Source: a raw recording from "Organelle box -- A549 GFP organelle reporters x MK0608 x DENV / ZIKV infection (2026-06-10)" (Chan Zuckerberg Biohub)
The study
Live A549 human lung adenocarcinoma cells carrying a GFP organelle marker and an mCherry virus reporter are filmed with or without dengue or Zika virus, in MK-0608 (an inhibitor of viral genome replication) or DMSO vehicle.

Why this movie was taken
It is one of 16 fields of dengue virus plus 30 uM MK-0608 with this marker; companions are infected with DMSO and uninfected with either. Fields may overlap and are not independent replicates. Top left: GFP-SEC61B (endoplasmic reticulum), maximum projection, perhaps not the cells' whole depth. Top right: label-free phase, one plane. Bottom left: mCherry pAL40, a dengue infection sensor; from general knowledge, such sensors are anchored in the endoplasmic reticulum and move into the nucleus once cut by viral protease. Bottom right: merge, GFP green, mCherry magenta. Four frames at 0, 6, 12 and 18 h after the first; filming began a few hours after virus was added, dose not given. Spinning-disk confocal, 0.352 µm per pixel. Fluorescence is reduced in size, gamma 0.7, fixed contrast, can saturate; no bleaching, drift or focus correction. Cells can move, divide or detach unseen between frames.

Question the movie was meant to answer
In virus-exposed cells given MK-0608, do sensor location, endoplasmic reticulum and cell shape or number change over 18 h, and in which cells?

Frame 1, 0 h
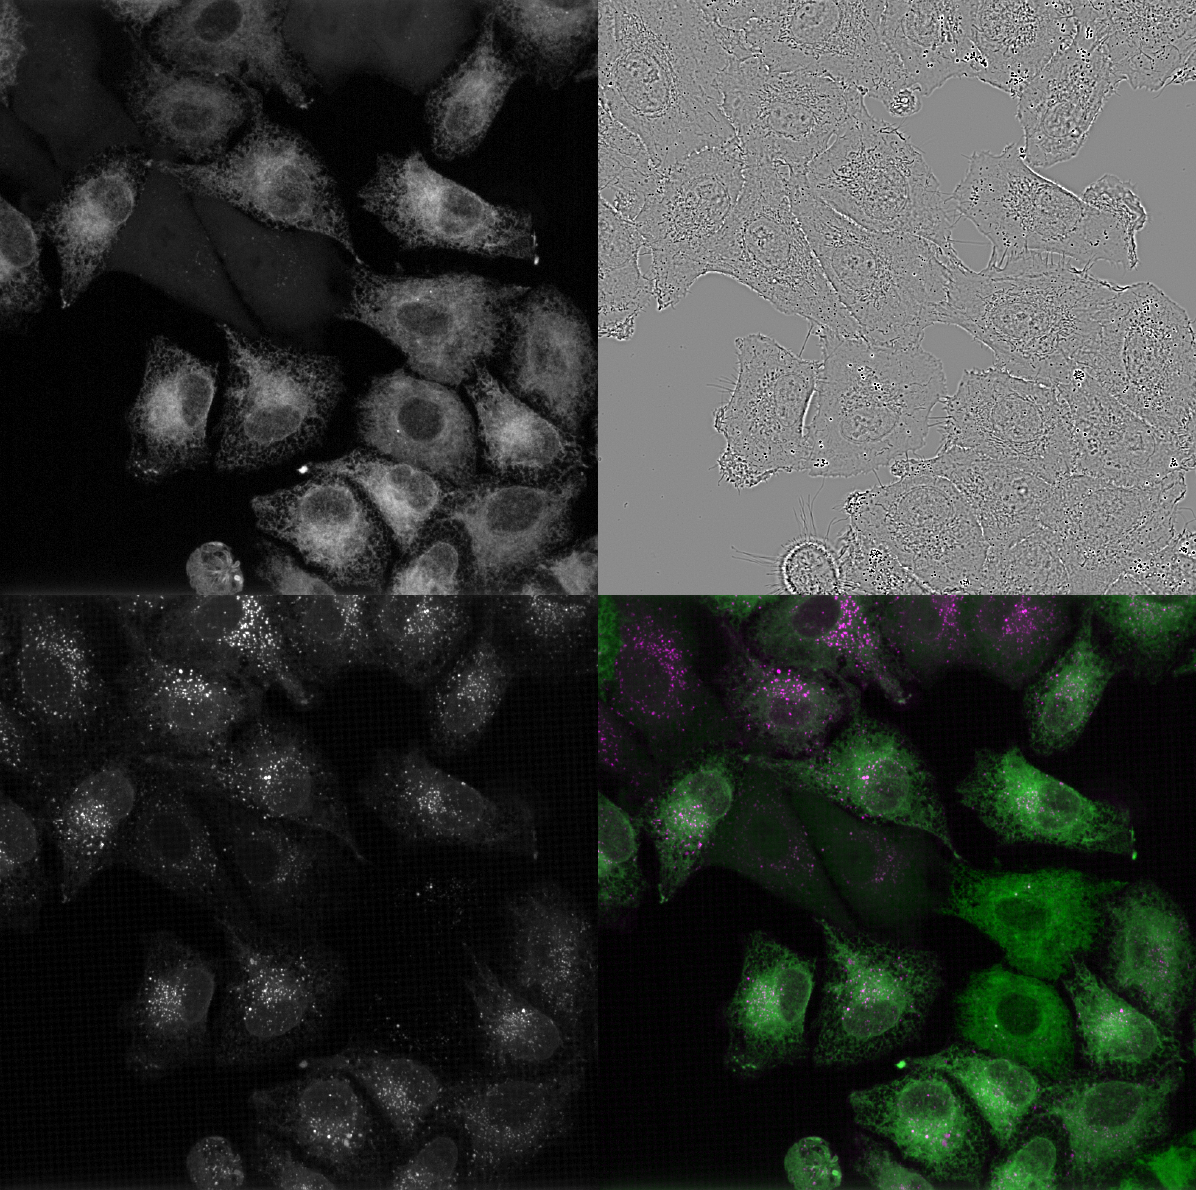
These A549 cells carry two endoplasmic reticulum (ER) readouts. SEC61B, a translocon subunit, marks the membrane where dengue translates its polyprotein and, in other work, builds replication compartments. The sensor, probably tethered to the same membrane, should release mCherry to the nucleus once viral NS2B-NS3 protease cuts it. MK-0608, a nucleoside analogue, should block the viral polymerase but not entry or first-round translation from incoming genomes, so the test is whether enough protease accumulates to trip the sensor.

Now, a few hours after virus was added, the cells show no clear sign of sensor cleavage. In sensor-positive cells mCherry lies in juxtanuclear puncta and a faint cytoplasmic haze with some nuclear rims, and no nucleus is brightly filled. The puncta may be sensor aggregates or lysosomes, where mCherry resists degradation. SEC61B outlines nuclear envelopes, dense perinuclear ER and open peripheral tubules, without obvious collapse. Expression is uneven: a central adjoining pair has little SEC61B and weak sensor, while two SEC61B-positive neighbours have almost no mCherry and cannot report infection. Most cells are flat and spread; one rounded cell held by retraction fibres, its ER in radiating streaks, is probably mitotic, though detachment is possible. Exposure to virus does not show which cells are infected.

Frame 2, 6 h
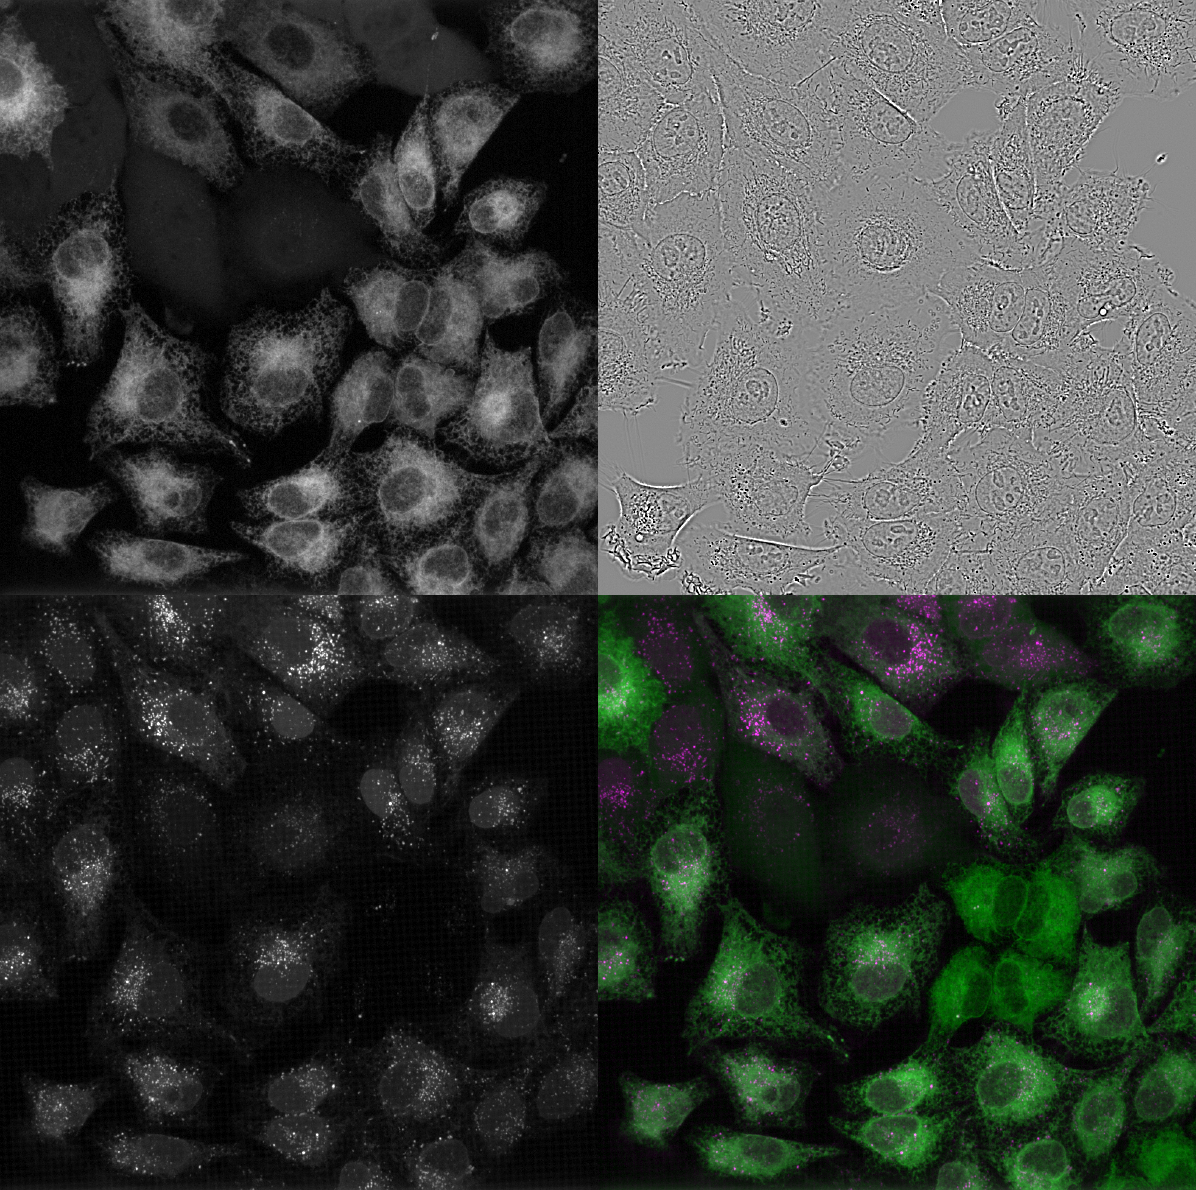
The cells kept proliferating through these 6 h, with no clear ER damage. The two SEC61B-positive, sensor-poor neighbours are now four smaller cells in two tight pairs, so both probably divided; the daughters still have almost no mCherry and cannot report infection. The rounded cell is gone and flat cells lie near its former place, which favours mitosis over death, though the gap does not prove it. Other new close pairs suggest further divisions, while the central low-SEC61B pair has stayed two broad cells. SEC61B still shows clear nuclear rims and open peripheral tubules.

The sensor has changed only modestly. Several nuclei, including that of a large central cell and some in the upper right, look evenly filled with faint mCherry while puncta persist beside them, and about three now exceed their surroundings more than threefold. Uninfected fields have at most one such nucleus at this hour, while a drug-free infected field has about 22. Genome replication therefore probably supplies most of the early protease, and MK-0608 is holding release back. The few filled nuclei here may report protease translated from incoming genomes or from a little escaped replication. The faintest ones barely differ from uninfected nuclei, so leaky cleavage or mCherry trapped as nuclei re-form after mitosis still fits those.

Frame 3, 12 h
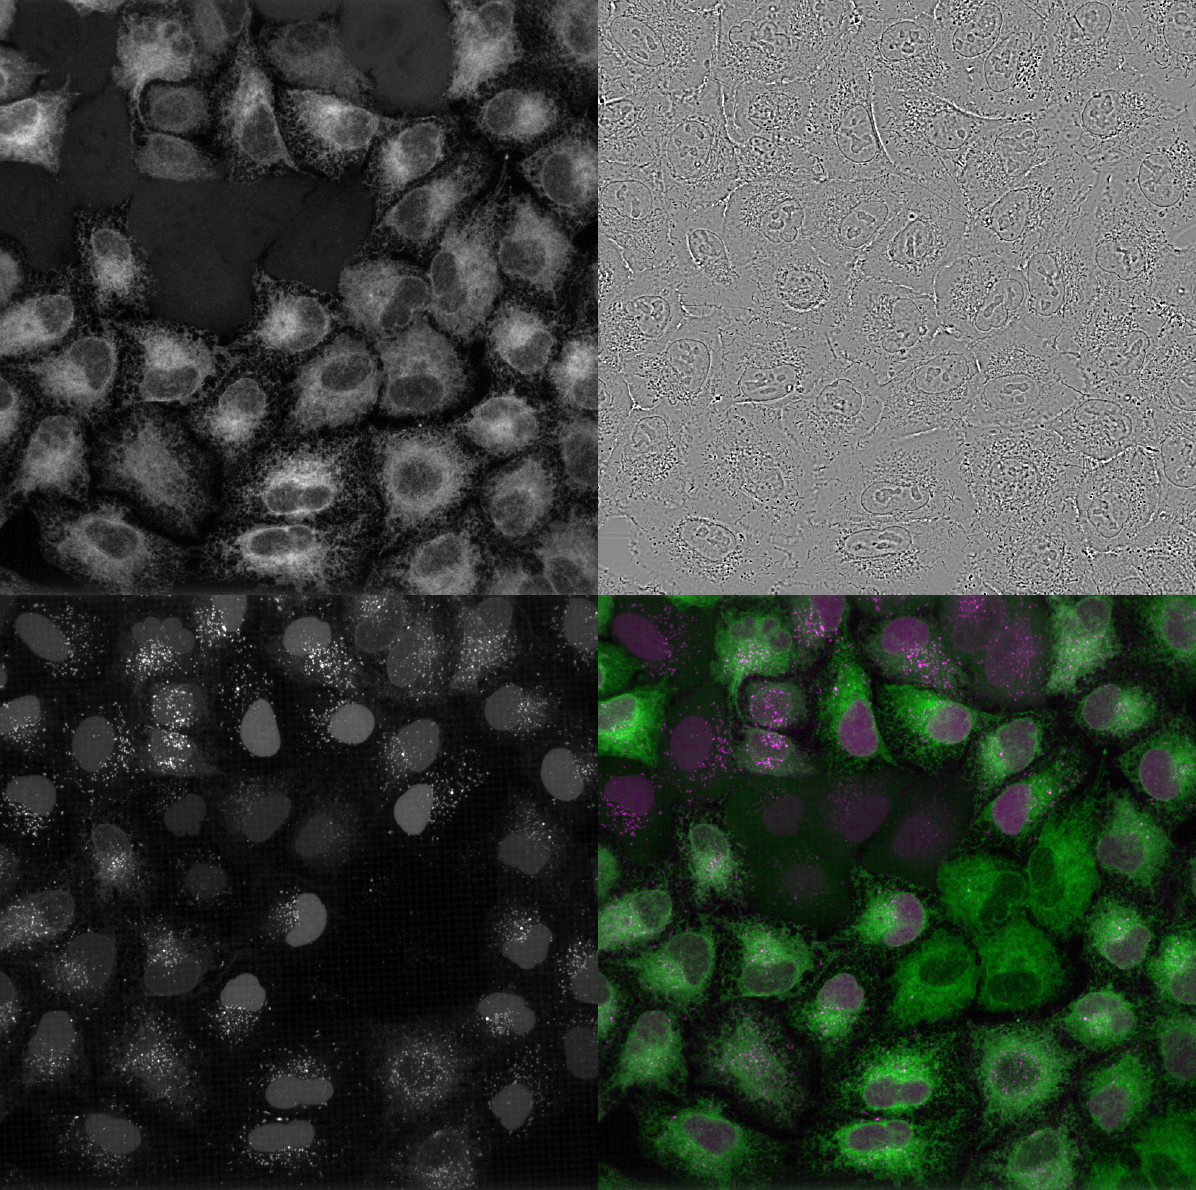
Sensor-derived mCherry has now built up in the nuclei of many cells, a clear change from 6 h: about 28 nuclei exceed their surroundings more than threefold, against three before. Several are strongly and evenly filled, with little cytoplasmic haze and puncta still beside them, which fits release from the ER better than higher expression alone. Uninfected cells, with or without MK-0608, keep the sensor in puncta and haze at this hour, so dengue protease is the likely cause. Drug-free infected cells are filled more widely and brightly, and already were partly filled at 6 h, so MK-0608 appears to delay release rather than prevent it. Whether the protease comes from incoming genomes or escaped replication is not shown. In other work a similar ER-anchored dengue reporter enters nuclei from about 8 h after infection and not in mock cells [PMC9640912].

Filling is uneven: a broad lower-right cell remains punctate, and a compact upper-left pair, probably new daughters of the single cell there at 6 h, is only partly filled. The four SEC61B-positive, sensor-poor cells have spread but their nuclei stay dark, so GFP bleed-through is unlikely.

The central low-SEC61B pair is now four cells, probably daughters, all with faint nuclear mCherry. ER rims and tubules persist, but one filled cell beside this group holds a small dense SEC61B spot in its nuclear indentation, perhaps early ER clustering. The lower pair has acquired indented or two-lobed nuclei, and an upper-left cell has several nuclear compartments; uninfected cells have such nuclei too, so they are not specific to infection.

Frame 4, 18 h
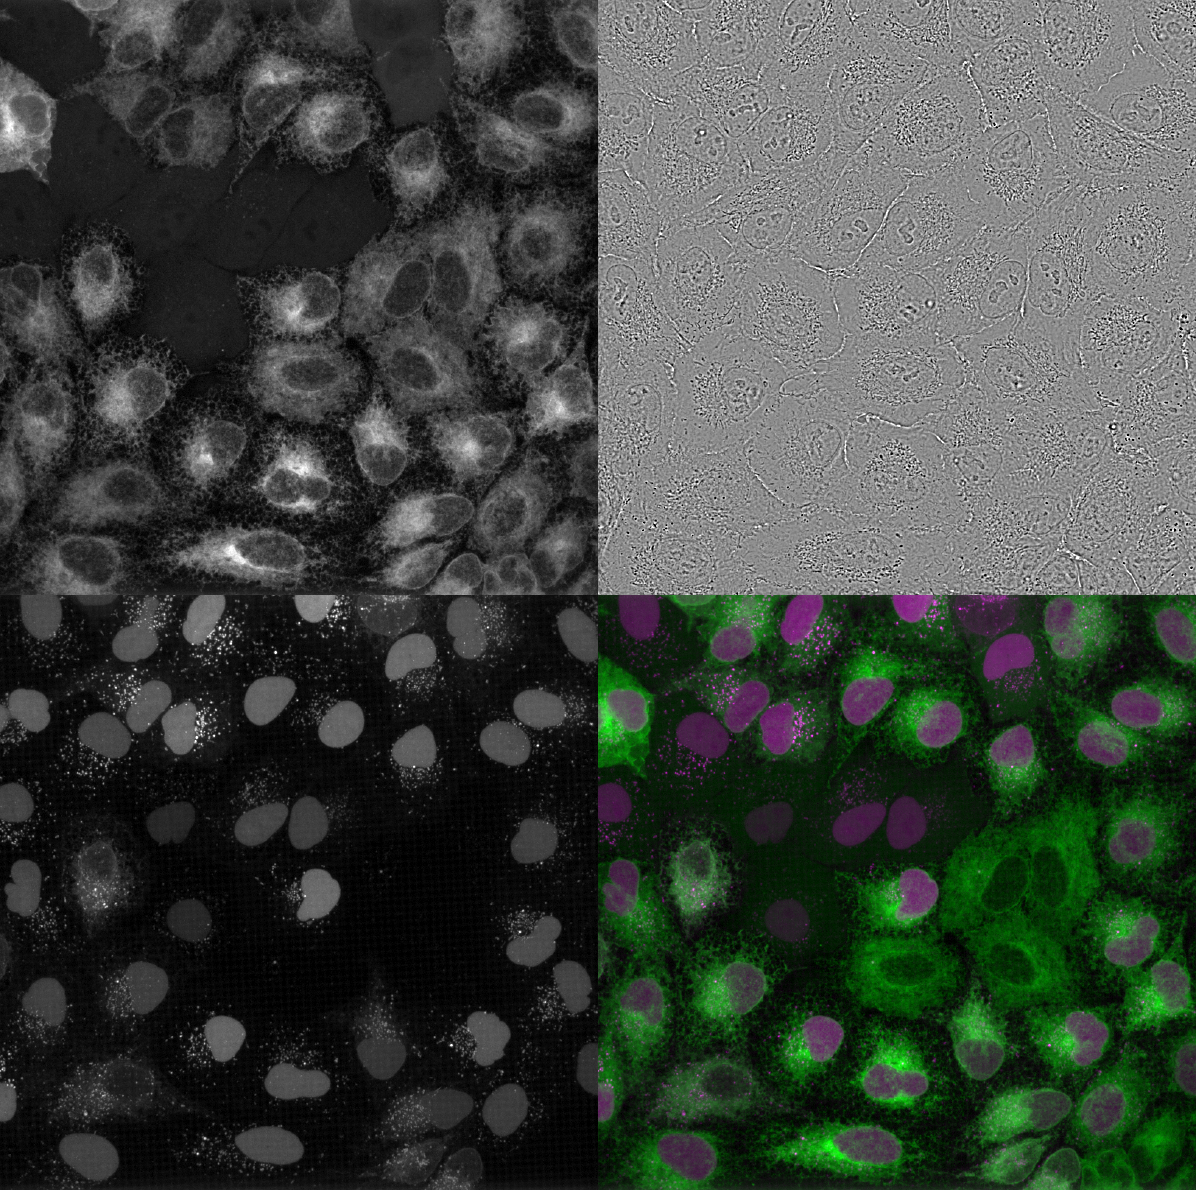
Sensor release has spread to most reporting cells. Nuclei are now filled evenly with mCherry and the cytoplasmic haze is low, while the remaining puncta probably hold aggregated or lysosomal mCherry, since uninfected cells carry them too. The upper-left pair that was only partly filled at 12 h is now bright, and two of the central low-SEC61B nuclei have roughly doubled in mCherry while the other two barely changed. A cell at the left and a broad lower-left cell still hold sensor in the cytoplasm around paler nuclei. Uninfected fields still show essentially no filled nuclei after the same 18 h, with or without the drug, so dengue protease is the likely cause. A drug-free infected field was almost fully filled by 12 h; these cells approach that state about 6 h later.

The ER changes too: several filled cells gather SEC61B into compact patches beside the nucleus, some in a nuclear indentation, while their peripheral tubules persist. The filled cell that had a small dense spot at 12 h now has a larger one. Flaviviruses concentrate host ER into perinuclear replication compartments in other work [PMC10754076]. Drug-free infected cells have larger, denser patches, and the crowded uninfected cells have broad perinuclear ER but few compact patches, so crowding alone explains them poorly. This favours remodelling by replication that escapes MK-0608, although nothing here marks viral RNA. The sensor-poor cells lack such patches, but their infection state is unknown.

The layer is nearly closed, with no obvious death. One lower two-lobed nucleus is now a smooth oval, so its lobing was probably a passing dent rather than failed division.

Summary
The sensor probably sits in the ER membrane until dengue NS2B-NS3 protease releases mCherry to the nucleus. MK-0608 should block genome replication but not entry or first translation. At 0 h, sensor-positive A549 cells held mCherry in juxtanuclear puncta and a faint haze, as uninfected cells do. Nuclei exceeding their surroundings more than threefold then rose from none to about 3 at 6 h, 28 at 12 h and 36 at 18 h. Three uninfected fields, two with the drug and one without, never had more than two. A drug-free infected field had about 22 at 6 h and 43 at 12 h. Dengue protease is therefore the likely cause, and MK-0608 appears to delay release by about 6 h without preventing it.

SEC61B kept clear nuclear rims and peripheral tubules throughout. A small dense spot appeared in one filled cell's nuclear indentation at 12 h, and several filled cells had compact juxtanuclear patches at 18 h; drug-free infected cells had larger ones from 6 h. The cells proliferated: two sensor-poor cells became four by 6 h, and the central low-SEC61B pair became four by 12 h. The layer was nearly closed by 18 h without obvious death.

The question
Largely answered. Sensor location changed in most reporting cells, faintly at 6 h, clearly at 12 h and most widely at 18 h. Exceptions at 18 h are a left cell, a broad lower-left cell and some small lower-right cells, which keep cytoplasmic sensor beside paler nuclei. The ER was largely preserved, but several filled cells formed compact SEC61B patches, few of which occur in uninfected fields at 18 h. Cell number rose and cells packed together, as in uninfected fields; indented or lobed nuclei also occur there and are not specific to infection. Four SEC61B-positive, sensor-poor cells cannot report infection. The approximately 6 h delay rests on one drug-free field and two drug-treated fields of one well, with 6 h sampling, so its size is approximate. The movie cannot say whether the protease comes from incoming genomes or from replication escaping the drug.

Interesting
1. Sensor-filled cells carry the compact SEC61B patches at 18 h, often in a nuclear indentation, whereas the sensor-poor four and the two unfilled left cells lack them. Larger patches without the drug and few in uninfected cells point to flavivirus-driven ER clustering, as in other work [PMC10754076], slowed by MK-0608. Confidence is moderate. Staining for double-stranded RNA, NS3 and pericentrin would test it against a centrosomal ER cluster.

2. The low-SEC61B central cells also fill their nuclei; two roughly doubled in mCherry between 12 and 18 h while the other two barely changed. Sensor release therefore does not need high GFP-SEC61B, and likely sisters may differ in protease or sensor dose. Confidence is high for the first point, low for the second. Frequent imaging with lineage tracking and NS3 staining would test it.

3. The small lower-right cells at 18 h show graded release, one nucleus evenly but moderately filled and others pale. They may be recent daughters of the broad punctate cell seen nearby at 12 h or of a pale-nucleus cell below it, with division diluting or delaying the signal, or they may be infected late. Confidence is low because the 6 h gap hides ancestry. Shorter intervals and viral RNA FISH would decide.

